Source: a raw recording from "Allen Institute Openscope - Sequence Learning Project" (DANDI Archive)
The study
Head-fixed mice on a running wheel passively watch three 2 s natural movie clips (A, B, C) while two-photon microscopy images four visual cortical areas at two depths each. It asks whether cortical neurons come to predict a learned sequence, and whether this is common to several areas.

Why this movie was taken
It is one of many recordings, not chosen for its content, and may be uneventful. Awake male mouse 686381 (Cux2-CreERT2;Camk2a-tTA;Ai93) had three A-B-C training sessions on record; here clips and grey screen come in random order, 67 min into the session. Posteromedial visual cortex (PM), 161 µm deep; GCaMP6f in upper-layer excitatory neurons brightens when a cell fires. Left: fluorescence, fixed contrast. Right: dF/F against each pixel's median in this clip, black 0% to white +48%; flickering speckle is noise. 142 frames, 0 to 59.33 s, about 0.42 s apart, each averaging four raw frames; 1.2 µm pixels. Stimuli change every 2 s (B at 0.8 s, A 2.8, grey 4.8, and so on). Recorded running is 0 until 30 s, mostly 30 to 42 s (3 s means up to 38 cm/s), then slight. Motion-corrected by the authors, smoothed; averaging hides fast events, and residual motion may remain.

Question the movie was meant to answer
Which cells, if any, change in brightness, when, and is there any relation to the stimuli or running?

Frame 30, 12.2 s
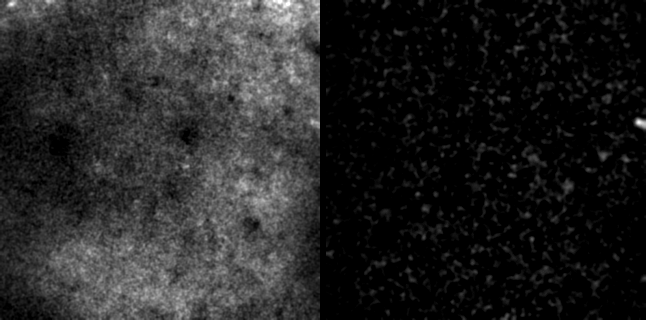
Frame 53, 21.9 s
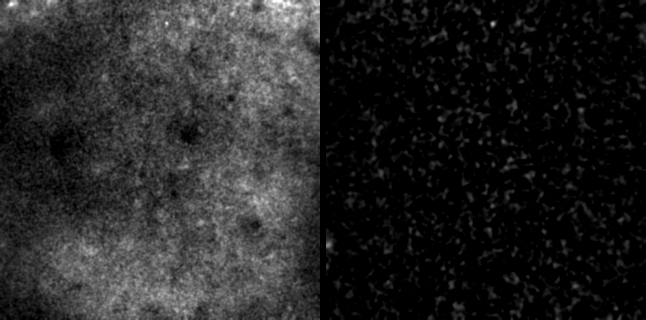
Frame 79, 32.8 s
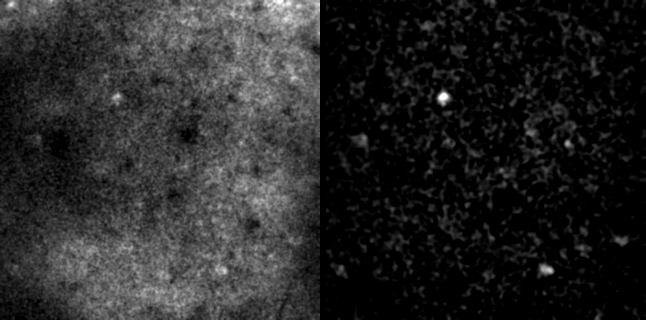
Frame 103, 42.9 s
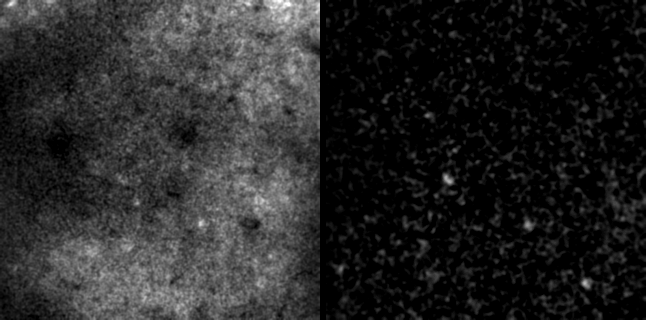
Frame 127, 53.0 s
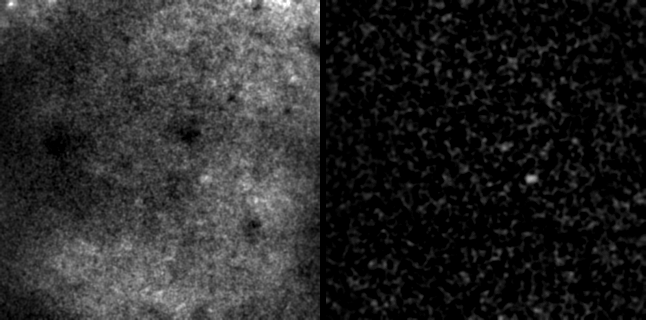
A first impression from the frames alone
A C-responsive neuron becomes much stronger once running starts and stays strong after running nearly stops. Seen: the kymograph shows weak signals near 11 and 15 s, nothing clear in C at 20.8 and 24.8 s, then bright bursts near 35, 37, 47 and 55 s and a smaller one at 41 s. The 47 and 55 s bursts come with little running, and 55 s is among the largest. Inference: a state change outlasting locomotion, or stimulus-specific potentiation after firing during the run, fits better than instantaneous running gain. A small depth change is an alternative: the raw soma looks ring-like at 37.0 s and more filled and elongated at 55.5 s.

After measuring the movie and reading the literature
Cell's film-clip response grows with running
One of 58 visual-cortex cells answered film clip C weakly or not at all while the mouse sat still and more strongly after it started to run, but only one trial shows strength with almost no running, so a lasting change is not established.

The test that would settle this, every C presentation of the session against pupil, face movement and depth, is not possible on a one-minute clip. What follows is one cell of 58, over eight presentations of C.

The cell is real and prefers C. While the mouse sat still, C gave two small clear responses (dF/F 0.17) and then two failures. Later C presentations gave 0.65, 0.29, 0.52 and 1.03. By peak, all four late responses exceed all four early ones. By window mean they do not: the 40.8 s response falls below that at 14.8 s.

Two parts of the first description fail. The burst at 34.9 s falls at the change from B to grey, during the fastest running. The largest C response, at 55 s, overlaps renewed running. Only 46.8 s shows a strong answer with almost no running, so persistence rests on one trial.

Could the processing have produced it? Averaging four raw frames (0.42 s) alters peak heights with timing, but summed signal gives the same six-fold difference. The clip's median baseline scales all trials alike. Display saturation clips the largest responses, which understates the rise. Sideways shifts and image structure are stable. Running means over 3 s may hide short movements. The one-minute excerpt is the main risk: eight trials cannot show how variable this cell usually is.

What else changed? Event rate more than tripled during running, then returned to near rest. At 55 s, four of five other C-selective cells exceeded their resting responses; at 46.8 s none did. B-selective cells were no stronger after the run. In an earlier recording of the same mouse and area, three of three C-selective cells were larger during a running bout and none stayed larger three to eight seconds later. That supports gain during running and speaks against a lasting change.

Variability is a serious rival. Three of twelve selective V1 cells in a motionless mouse stepped up between clip halves, and one cell in a continuously running mouse fell about ten-fold.

My inference is a known kind of effect: behavioural state raises this cell's preferred response, with the 46.8 s trial due to lingering arousal, unrecorded movement or chance. The cause is untested. The nearest paper, PMC8967903, reports mixed running modulation in PM cells. Enhancement by viewing while running is published, but over days in V1. The dataset record states no such result, and I found no paper on it. What is left as new is one trial in one cell.

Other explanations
Ordinary trial-to-trial variability picked out after the fact, about 32%. For: another C cell here gave 21.0 z at rest (14.8 s) and 3.0 z after the run; median coefficient of variation is 0.67-0.89 in the four movies with several selective cells; in the motionless V1 movie 3 of 12 selective cells step fully upwards, one 3-fold; in the always-running movie one cell fell about 10-fold and one rose 4-fold. Against: this 6-fold rise is the largest upward change among 43 selective cells in 6 movies and coincides with the run.
Lasting C-specific potentiation by pairing firing with running, about 4%. For: 46.8 and 54.9 s in this cell. Against: 0 of 5 other C-selective cells raised at 46.8 s; 1 of 58 cells (this one) is both above its resting maximum and above 6 z at 46.8 and 54.9 s; 0 of 3 same-mouse C cells persist. Specificity to C is hardly tested: the cell has little response to anything else.
Depth change or residual motion, about 2%. Against: stable structure, shifts and baseline, no trend in core/rim ratio, an A cell with equal peaks of 18.5, 18.0 and 17.6 z (the last at 38.8 s, as running ended). Brief shifts within a four-frame average cannot be excluded.
Sequence history, about 2%: at rest it answers C after B (2 of 2) but not after grey (0 of 2); late, its two largest C responses follow grey.

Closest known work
Nearest: PMC8967903 (opened, passages). Two-photon Allen data from six visual areas including PM, natural movies included: individual cells tuned up, down or non-monotonically by running, net correlation often negative in PM, and in up-modulated cells (drifting gratings) mainly the preferred stimulus enhanced. Same: mixed running gain of preferred responses. What is left here: one cell's sequence across a run, with one strong near-rest trial.
PMC8397750 (opened, passages): V1 movie responses are precisely timed episodes with variable gain; differs in area and in weeks.
PMC11839951 (opened, passages): internal states during natural movies follow pupil and face better than running; electrophysiology.
PMC12796763 (opened, passages): locomotion improves speed tuning in PM; dot fields.
PMC11281783 (opened, passages): cholinergic axons carry a binary locomotion signal; no test of clip selectivity.
PMC11383382 (opened, passages): viewing one stimulus while running enhances it in V1, after an hour a day for days; here at most seconds.
PMC9020820 (opened, passages): behavioural state changes movie responses in dLGN.
PMC5105162 (abstract only): neuromodulatory fluctuations in quiet waking and locomotion. PMC4070284 (abstract only): stimulus-specific recovery with locomotion.

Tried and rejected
Depth change from ring-like or filled soma: core/rim shows no epoch trend and saturation explains the filled look. Image-correlation dip at 55 s as a body-movement sign: vanishes once active pixels are masked. The 35 s burst as a C response: excluded by its time. A population state lasting after the run: event rate near rest. A shared C step: 0 of 57 other cells separate fully. A general gain after the run: B-selective cells are not stronger at 44.8 and 50.8 s; 3 of 4 are weaker than their resting mean at both. Full separation of late and early trials as a robust fact: fails when the window mean replaces the peak. Selective cells come from a loose permutation screen on 8-bit display frames; its membership changes with details, and the C cells quoted are the union of both runs.

